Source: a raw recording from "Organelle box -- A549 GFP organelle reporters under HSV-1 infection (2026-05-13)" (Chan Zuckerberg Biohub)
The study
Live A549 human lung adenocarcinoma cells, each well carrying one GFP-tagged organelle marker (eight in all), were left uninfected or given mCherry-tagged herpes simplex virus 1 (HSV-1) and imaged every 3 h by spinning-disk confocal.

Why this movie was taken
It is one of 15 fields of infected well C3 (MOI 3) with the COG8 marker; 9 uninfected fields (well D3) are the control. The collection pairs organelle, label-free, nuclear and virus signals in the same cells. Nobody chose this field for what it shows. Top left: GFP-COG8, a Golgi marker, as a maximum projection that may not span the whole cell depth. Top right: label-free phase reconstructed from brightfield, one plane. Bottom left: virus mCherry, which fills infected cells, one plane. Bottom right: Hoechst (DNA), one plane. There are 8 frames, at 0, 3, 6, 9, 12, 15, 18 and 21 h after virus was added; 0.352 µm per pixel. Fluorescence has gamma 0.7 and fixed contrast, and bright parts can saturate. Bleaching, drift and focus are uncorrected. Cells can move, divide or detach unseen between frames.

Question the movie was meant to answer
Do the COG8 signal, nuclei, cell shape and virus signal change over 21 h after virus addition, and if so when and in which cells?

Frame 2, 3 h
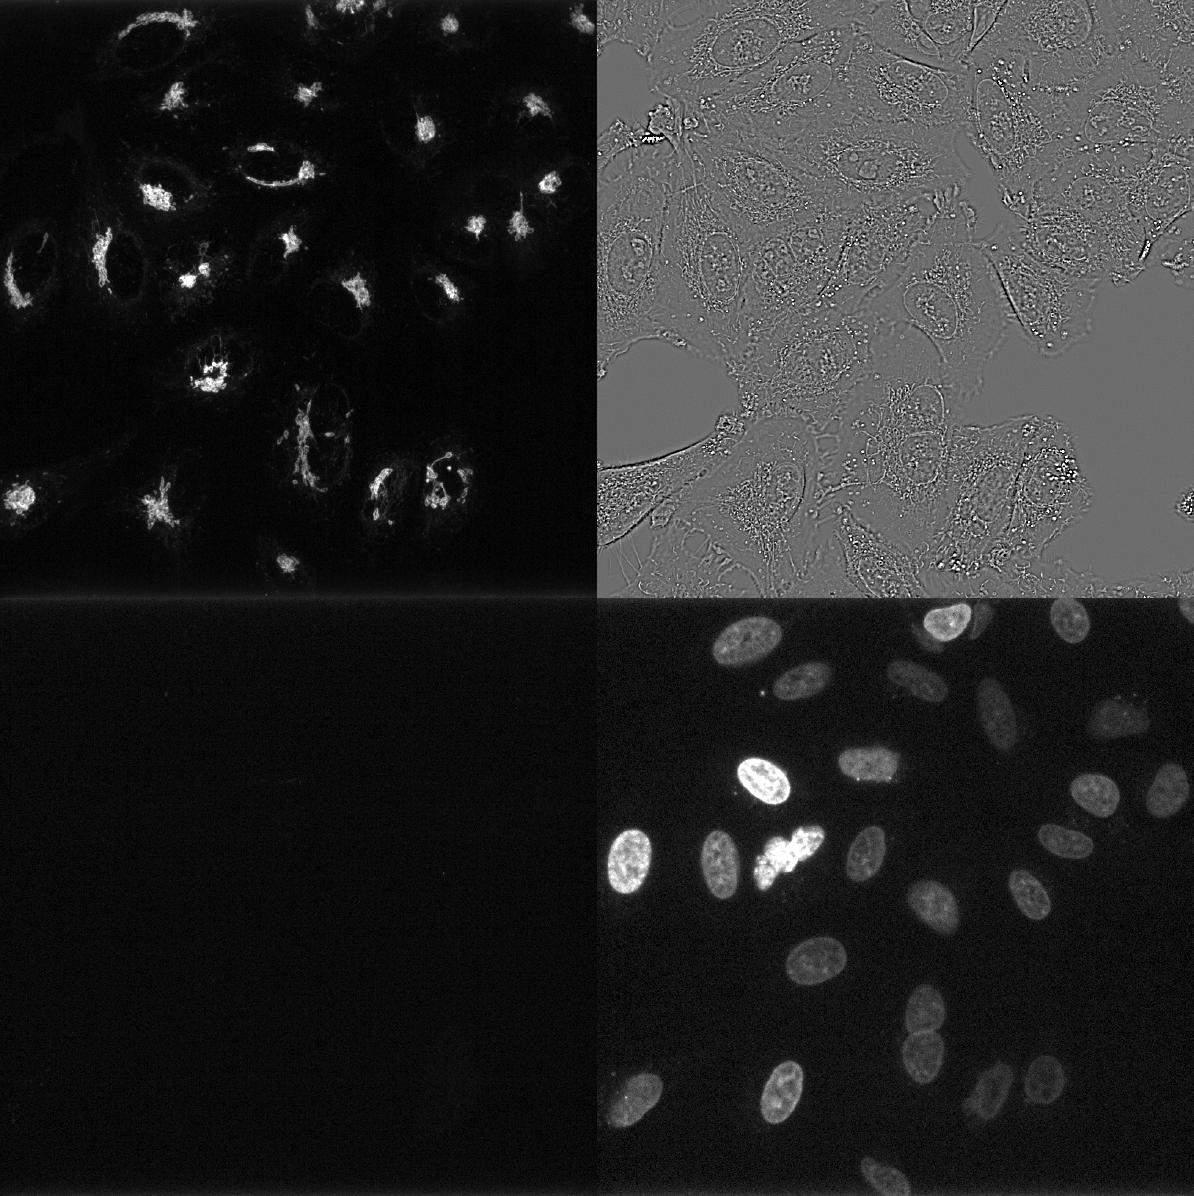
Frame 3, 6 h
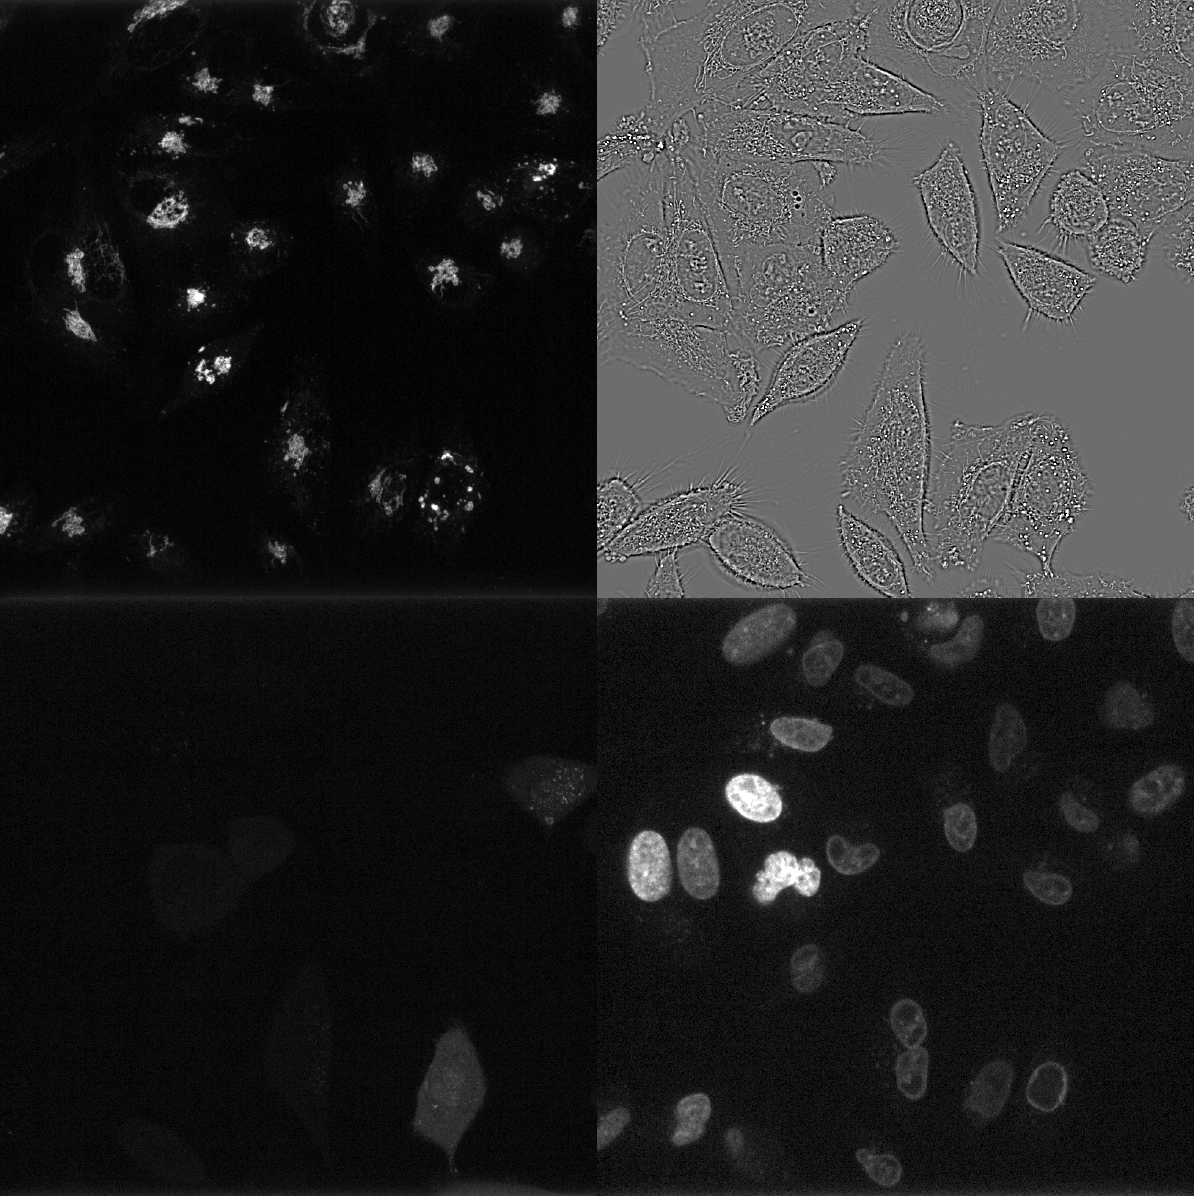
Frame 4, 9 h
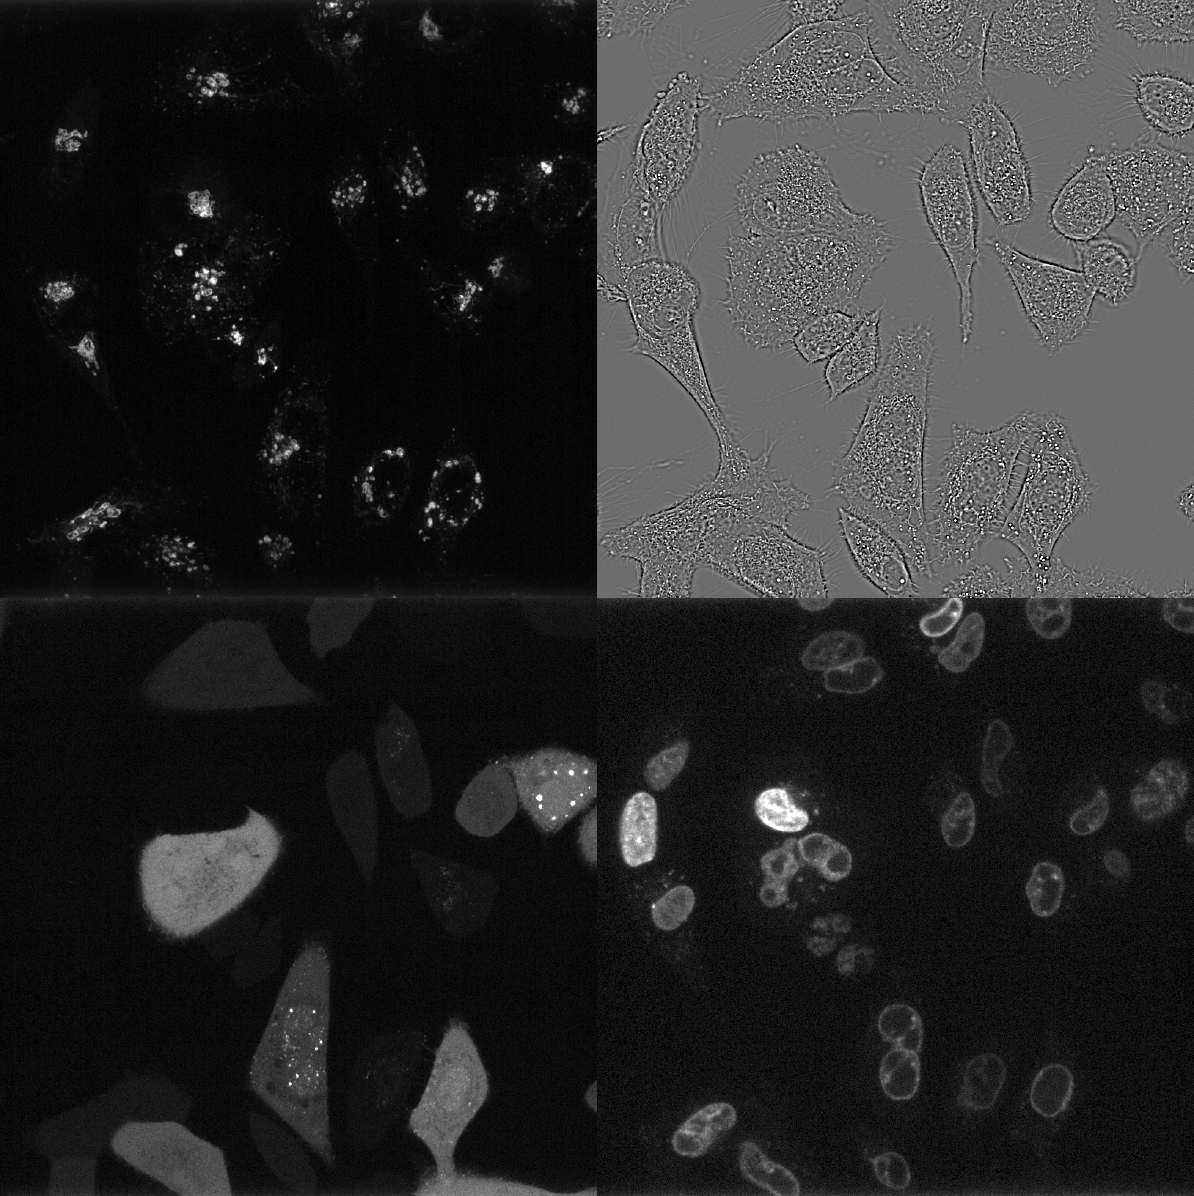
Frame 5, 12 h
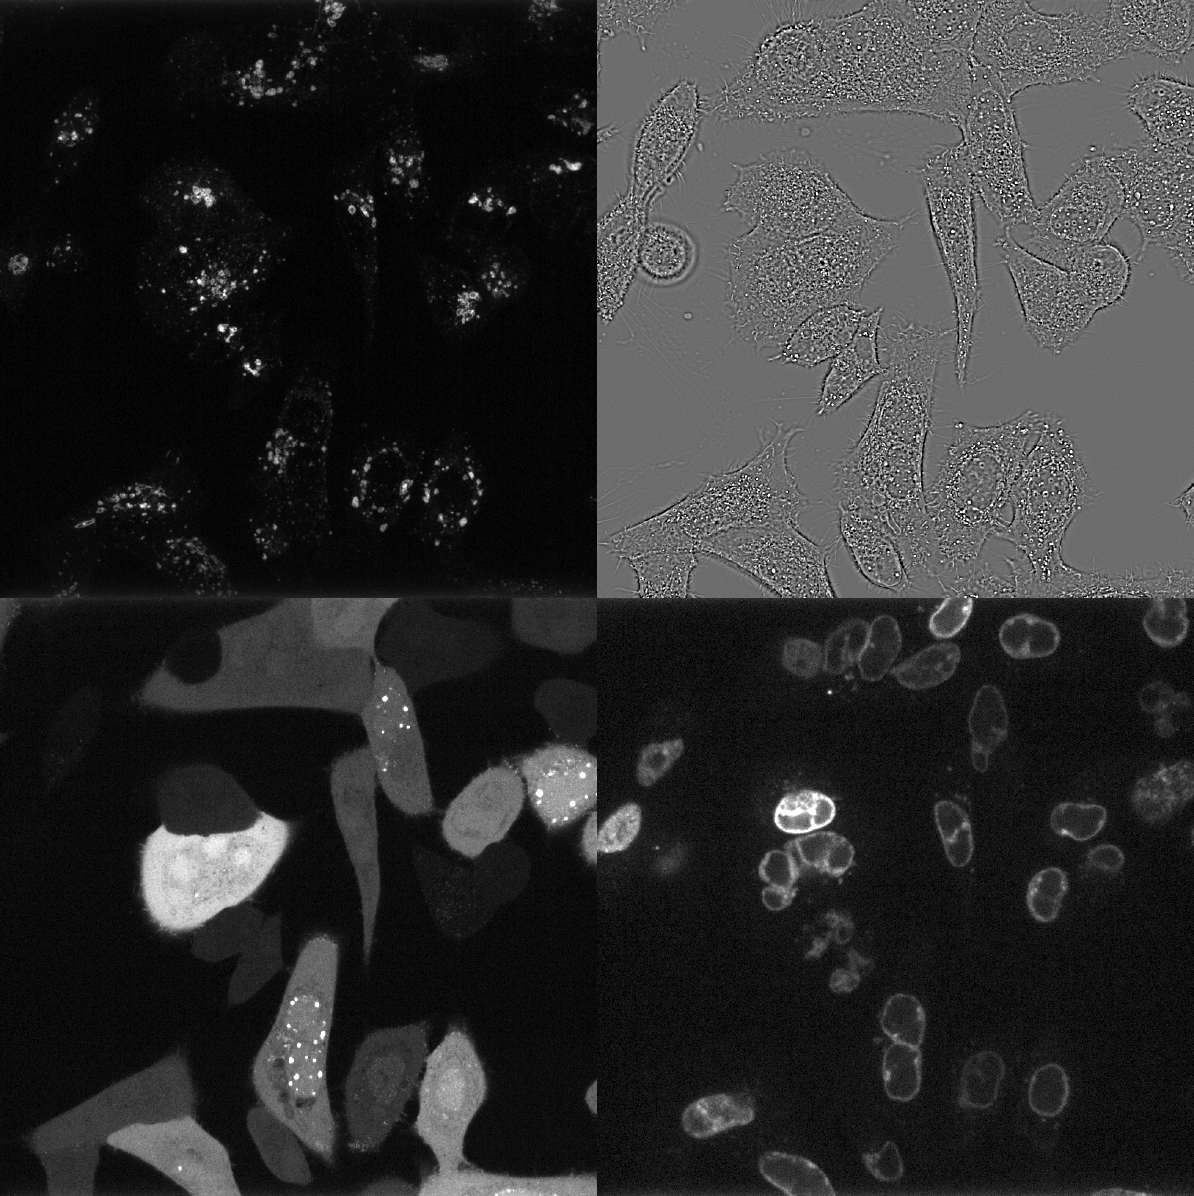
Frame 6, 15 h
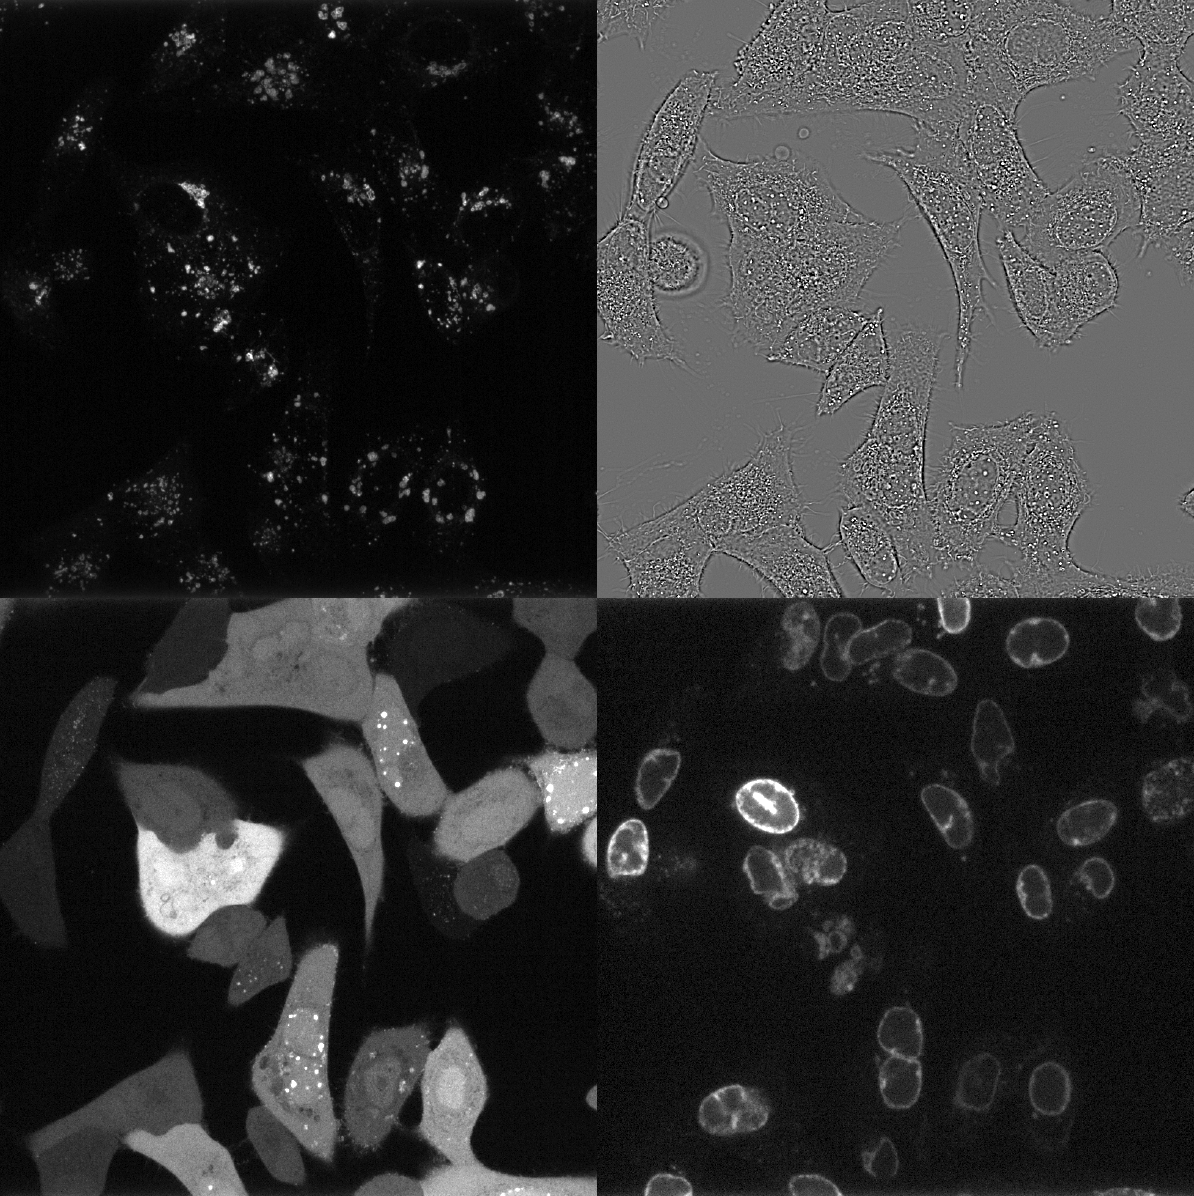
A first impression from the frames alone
A wave of cell retraction before the reporter, followed by partial respreading. Seen: cells that were flat at 0-3 h become refractile spindles and ovals with wide gaps by 6 h, many without detectable mCherry. By 12-15 h several of the same area's cells are broad and flat again, now mCherry-positive with rimmed nuclei. The earlier notes report that two other infected fields also lose coverage at 6 h and that uninfected fields do not. Inference: this is a transient contraction that many cells enter and partly leave while infection continues, so it is unlikely to be ordinary terminal cytopathic rounding. Candidates are an immediate-early viral effect on adhesion or Rho signalling, a response to incoming particles or inoculum components, or a paracrine signal from a few early cells. A well-specific handling effect cannot be excluded.

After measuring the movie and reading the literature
Herpes-infected cells shrink early; a few respread
In all four infected fields examined, lung cells pulled in their edges within 3 to 6 hours of adding herpes virus, many before the virus's red label was visible, and a few of them later flattened again while infection went on.

What is missing comes first: no mock or UV-inactivated inoculum, no second infected well, no early viral marker, and 3 h between frames. The cause of what follows is therefore untested.

A549 cells given HSV-1 pull in early. At 0-3 h they are flat and nearly confluent; by 6 h many are refractile spindles and ovals trailing retraction fibres. Cell coverage falls from .81-.88 at 3 h to .67-.82 at 6 h in 4 of 4 infected fields, and 0 of 2 control fields show a fall. The drop holds at four thresholds and the gaps and fibres are plain to see, so focus or a single-plane view does not make it.

The reporter comes later. Of 27 followed cells, 19 had no measurable mCherry at 6 h, and 18 of those 19 became clearly positive. A dark cell may already be making early viral proteins; the reporter's promoter is not stated, and faint signal may fall out of plane. I cannot say whether retraction precedes nuclear change: reporter-dark nuclei already differ from controls in rim/core ratio at 3 h (p=0.01), though not significantly at 6 h. In the main field the Golgi often still looks compact at 6 h, by eye.

Respreading is real but shown only in examples. I outlined four cells because they looked as if they respread. Two grew clearly, from 295 to 650 and from 440 to 1190 um2; a third broadens by eye but its mask touches neighbours; the fourth grew and re-rounded. Leaky automatic areas for all 27 cells rise in 14 and fall in 13 from 6 to 15 h, and fall in 16 by 18 h. Field recovery is only 0-.07. General recovery is not supported.

Infection of each cell as the cause (about 60%) is an inference. Against it, mCherry at 6 h does not predict retraction in any field, and nearly all cells become positive anyway. Staggered timing rests on three cells with uncertain links, one still dark at 15 h. An inoculum or paracrine effect (20%), a well effect (10%) and ordinary rounding (10%) remain. 'Wave' is unsupported; Rho, ICP0 and US3 are untested.

The record reports none of this. Contraction then respreading is known for vaccinia. HSV-1 rounding is described at late-gene onset; a label-free study saw no volume oscillation with HSV but sampled it only at 0 h and from 8 h. What is left as new is retraction by 6 h before visible reporter, reversed in a few cells. My search covers older rounding papers poorly. Ten-minute filming with mock and inactivated inoculum in replicate wells would settle it.

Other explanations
1. Inoculum or paracrine effect on all cells, infected or not: about 20%. For: no correlation with mCherry at 6 h (22); nearly whole-field response. Against: most of it is delayed 3-6 h and not every cell retracts together. Mock or UV-inactivated inoculum would decide.
2. Well-specific handling, medium or temperature: about 10%. For: one well each. Against: the control well only gains coverage (13); coverage in infected fields falls over 3-9 h, not in a single frame.
3. Ordinary one-way cytopathic rounding that begins early, with a few shape fluctuations: about 10%. For: 13 of 27 automatic areas fall from 6 to 15 h and 16 of 27 from 6 to 18 h (19); little or no field recovery; one outlined cell re-rounds. Against: cells f, l and the main spindle flatten (26, 37).
4. Focus or threshold artefact: excluded as the cause of retraction (gaps, fibres, four thresholds). It can account for part of the field-level recovery, because background texture rises late (12).
5. Mitotic rounding: possible for occasional round cells at 3 h; not for the interphase nuclei of most retracted cells (14).

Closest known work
Nearest: PMC5425256 (passages read): vaccinia makes HeLa contract and bleb, maximal near 3 h 40 min, then respread, needing F11 and RhoC-ROCK. Same sequence; different virus, gene named.
PMC7948757 (passages read): HSV-1 dual reporter in HFF; cells 'start to round up' at stage 3, when late gC-mCherry appears; rounded and blebbing at stage 4, with Golgi fragmentation. Here retraction is seen before visible mCherry, but the reporters differ and no timing contradiction is proved.
PMC6249643 (passages read): label-free; volume oscillations in vaccinia 'but not HSV and RV'; HSV-1-GFP MOI 10 in HeLa sampled at 0, 8, 10, 12, 14, 16 h, CPE from 8-10 h. The 3-6 h window was not sampled for HSV, and the cell line differs.
PMC2882321 (abstract only): ICP0 dismantles microtubules; possible mechanism.
PMC5215335 (abstract opening only), PMC5086611 and PMC7694389 (abstracts only): adhesion or US3-actin leads, not tested.
Left as new: retraction by 6 h in A549 with HSV-1 before visible mCherry, with a few cells respreading. Early HSV rounding as such is known.

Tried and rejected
A low texture threshold (12) counted fibres as cell and hid much of the dip; replaced by thresholds 5-11 with an outline check (13). Automatic per-cell areas (19) leaked; they are reported only because their near-even rise/fall split counts against general respreading. Nuclear area shows no dip in reporter-dark nuclei (210 um2 at 6 h, 211 at 3 h; 22). Perinuclear phase texture in reporter-dark cells rises from 36.6 (3 h) to 41.0 (6 h), control 32.0 (p=0.007, nuclei pooled from one well); it is already somewhat high at 3 h. Correlation of mCherry with retraction at 6 h: none (22). My earlier statement that retraction precedes chromatin change is withdrawn, because of the 3 h rim/core difference (27). Spatial spread of a 'wave' was not tested.

DISPLAY AND SAMPLING: phase, mCherry and Hoechst are single planes. A rounded cell can leave the plane, so weak mCherry at 6 h could be missed and nuclear rim/core shifts with focus; the gaps and retraction fibres cannot be made this way. COG8 is a maximum projection, so a thicker cell can look more compact. Gamma and the black point could hide the faintest mCherry. No averaging over time. Respreading cells were picked by eye.

